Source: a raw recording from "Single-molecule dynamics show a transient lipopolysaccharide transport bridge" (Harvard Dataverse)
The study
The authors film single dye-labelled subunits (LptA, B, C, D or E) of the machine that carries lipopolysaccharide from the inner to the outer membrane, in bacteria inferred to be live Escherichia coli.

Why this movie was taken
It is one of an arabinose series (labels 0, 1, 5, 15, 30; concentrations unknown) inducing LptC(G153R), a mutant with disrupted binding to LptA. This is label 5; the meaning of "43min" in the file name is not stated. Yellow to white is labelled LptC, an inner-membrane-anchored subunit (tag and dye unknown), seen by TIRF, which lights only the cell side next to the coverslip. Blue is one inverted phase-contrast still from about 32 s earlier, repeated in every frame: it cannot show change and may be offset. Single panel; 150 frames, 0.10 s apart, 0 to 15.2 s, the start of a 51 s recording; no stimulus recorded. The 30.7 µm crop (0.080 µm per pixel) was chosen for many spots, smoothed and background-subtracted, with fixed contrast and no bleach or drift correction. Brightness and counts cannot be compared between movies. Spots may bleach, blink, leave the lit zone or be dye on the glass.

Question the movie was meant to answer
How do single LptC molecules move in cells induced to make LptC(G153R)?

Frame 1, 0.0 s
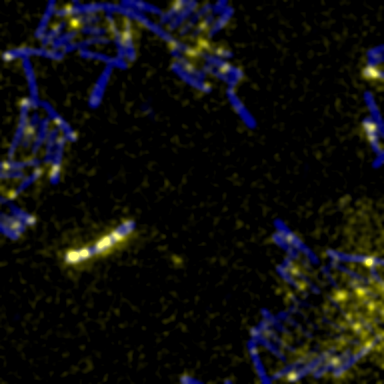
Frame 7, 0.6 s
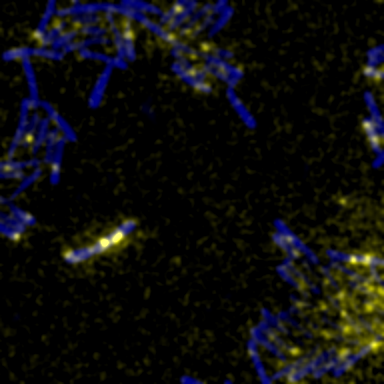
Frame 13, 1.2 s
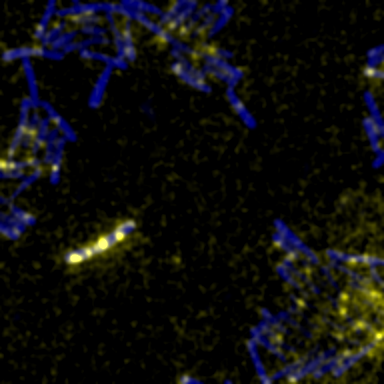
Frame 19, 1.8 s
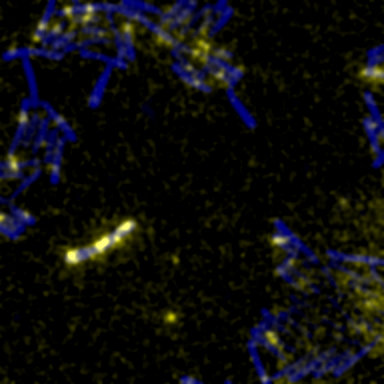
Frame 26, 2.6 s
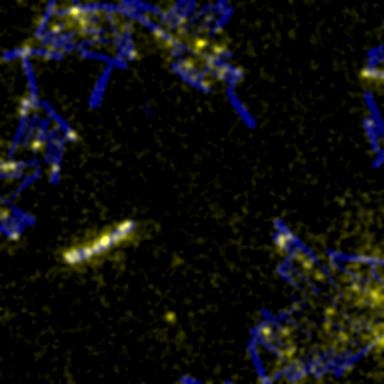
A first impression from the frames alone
Held LptC is scarcer here than without inducer, but the dose order is not monotonic. Movie measurement from the summary: about 6% of 0.6 s track segments stayed within 0.15 µm here. The figure was 7-8% in another label-5 movie, 9% at label 1, 13% at label 30 and 24-25% in two uninduced movies. Frames agree that most foci are rearranged or replaced within an image or two. Inference: a little G153R may already empty the bridges, for example by occupying LptB2FG in place of wild-type LptC, while the rise at label 30 could be aggregation or another slow state. The duller alternative is that dense fields break or mislink tracks and hide held molecules.

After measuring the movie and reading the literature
Mutant LptC leaves fewer LptC molecules held still
In all four movies of bacteria induced to make an LptC mutant that docks poorly to LptA, fewer places held a glowing LptC spot still than in two uninduced movies, but the odd dose order in the first report did not come back and the cause of the fall is untested.

The controls that would settle the cause were not available: no wild-type LptC induction, no protein blot, no matched day. The comparison is four induced movies against two uninduced ones.

LptC is the inner-membrane anchor of the protein bridge that carries lipopolysaccharide outward. Docked through LptA to the outer membrane it should sit still; undocked, it should wander. The first reader proposed that cells making LptC(G153R), which docks poorly, hold fewer LptC molecules still, with an unexpected dose order.

The fall is seen in 4 of 4 induced movies when distinct places where LptC pauses are counted: 1.3-2.7 per 100 segments, against about 11 in 2 of 2 uninduced movies, with intervals that do not meet. The raw held fraction is weaker evidence: 2-13% induced and 18-26% uninduced, but both label-5 intervals overlap the uninduced ones. In this movie 20 of 24 held segments are one spot that stays in place throughout.

Other measurements go against a clean separation. Among the brightest spots one label-5 movie holds as many as an uninduced one (4/12 against 5/20), and a track-free autocorrelation does not separate the groups.

Crowding does not explain the fall: densities overlap and simulated fixed spots are recovered similarly, overlaying an induced movie keeps 68-91% of uninduced held sites, and isolated spots fall too. Drift is under 0.1 µm. Held sites in uninduced movies are 15-20 times denser inside cells than outside, so they are not dye on glass.

The dose order is not reproduced. Labels 1, 5 and 30 cannot be told apart per site, and my raw order (1, 30, 5) differs from the quoted one (5, 1, 30). No aggregation at label 30 is needed.

Excerpting matters. Each movie is a spot-rich crop of a larger field, the first 15 of 51 s, smoothed and separately contrasted. TIRF projection and 0.1 s exposures blur fast molecules. Crop choice or labelling could shift held fractions between movies, and label 1 has the noisiest background. Simulated spots argue against a detection effect but cannot exclude a choice of unusual fields.

The mechanism is untested. Loss of LptA docking fits best, but mobile LptC was not consistently faster, and simple excess of LptC remains possible.

The record calls this dataset Figure 2 panel b of a paper on transient bridges, with a dose series and controls, so the fall is probably what that panel plots; the paper could not be read. The nearest paper opened says only that G153R is detrimental for growth. What may be left as new, a flat response from the lowest dose, rests on single movies.

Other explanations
(1) Crowding hides held molecules: insufficient. Densities overlap, overlay keeps 68-91% of sites, isolated spots fall too. About 5% for the main effect. 
(2) A real non-monotonic dose response with aggregation or another slow state at label 30: not supported, 2.7 sites per 100 segments overlaps labels 1 and 5, raw 0.040. About 5%. 
(3) Dye on glass gives the uninduced held spots: against, 96-133 sites per 1000 µm² in cells, 6-7 outside. About 5%. 
(4) Any extra LptC, or arabinose, lowers the labelled held pool: not testable here; wild-type induction movies are said to exist. About 30% as contributor. 
(5) Day, labelling, brightness or choice of crop: held spots are slightly brighter in uninduced movies (LoG 59-63 against 52-59), label 1 has the noisiest background (MAD 3.1) and longest mobile jumps (0.175 against 0.130-0.145 µm), and its outlines may be offset. This could deepen label 1, less easily label 30, whose noise is lowest. About 15%.

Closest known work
Nearest paper opened: PMC4986956 (keyword passages) states that LptC G153R is detrimental for growth; same mutant, but no imaging or dynamics. 
PMC12498426 (opened at keyword passages) cites the source for LPS binding stabilising the Lpt bridge and extending its lifetime; in-vitro LptB2FGC, no G153R tracking. 
PMC10842706 (source; tried, not readable): by title and record the same experiment and very likely the same fall. 
PMC7237710 (opened, no G153R match; abstract read): thanatin targets the LptC-LptA interaction and impairs Lpt complex assembly; drug and biochemistry. 
PMC8727689 (opened, no G153R match). PMC9972910, PMC3944529, PMC10794137, PMC13742822 (opened, searched words absent). PMC12738788 (opened, unrelated matches only). 
Left as possibly new: only the flat dose response, which is not established.

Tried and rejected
Raw held fraction as a dose readout: rejected where few sites give most held segments (main 20 of 24). Frame-shuffled null: 24-26 segments in the main movie, 67-77% 'held', which exposed the permanent site. Higher thresholds: labels 1 and 30 stay below uninduced, but label-5 grey does not at 60 (4/12 against 5/20); distinct sites were not recounted at these thresholds. Step limits 0.3-0.7 µm and radii 0.10-0.25 µm: the induced raw fractions are all below both uninduced, but the gap narrows at 0.25 µm (0.12-0.27 against 0.32-0.38 at a 0.5 µm step). Autocorrelation: does not separate the groups. Faster mobile LptC as sign of displacement: not found consistently. Two further label-5 movies not opened (limit of five). Random thinning of spots not run, because thinning breaks tracks; overlay and isolated-spot tests used instead.

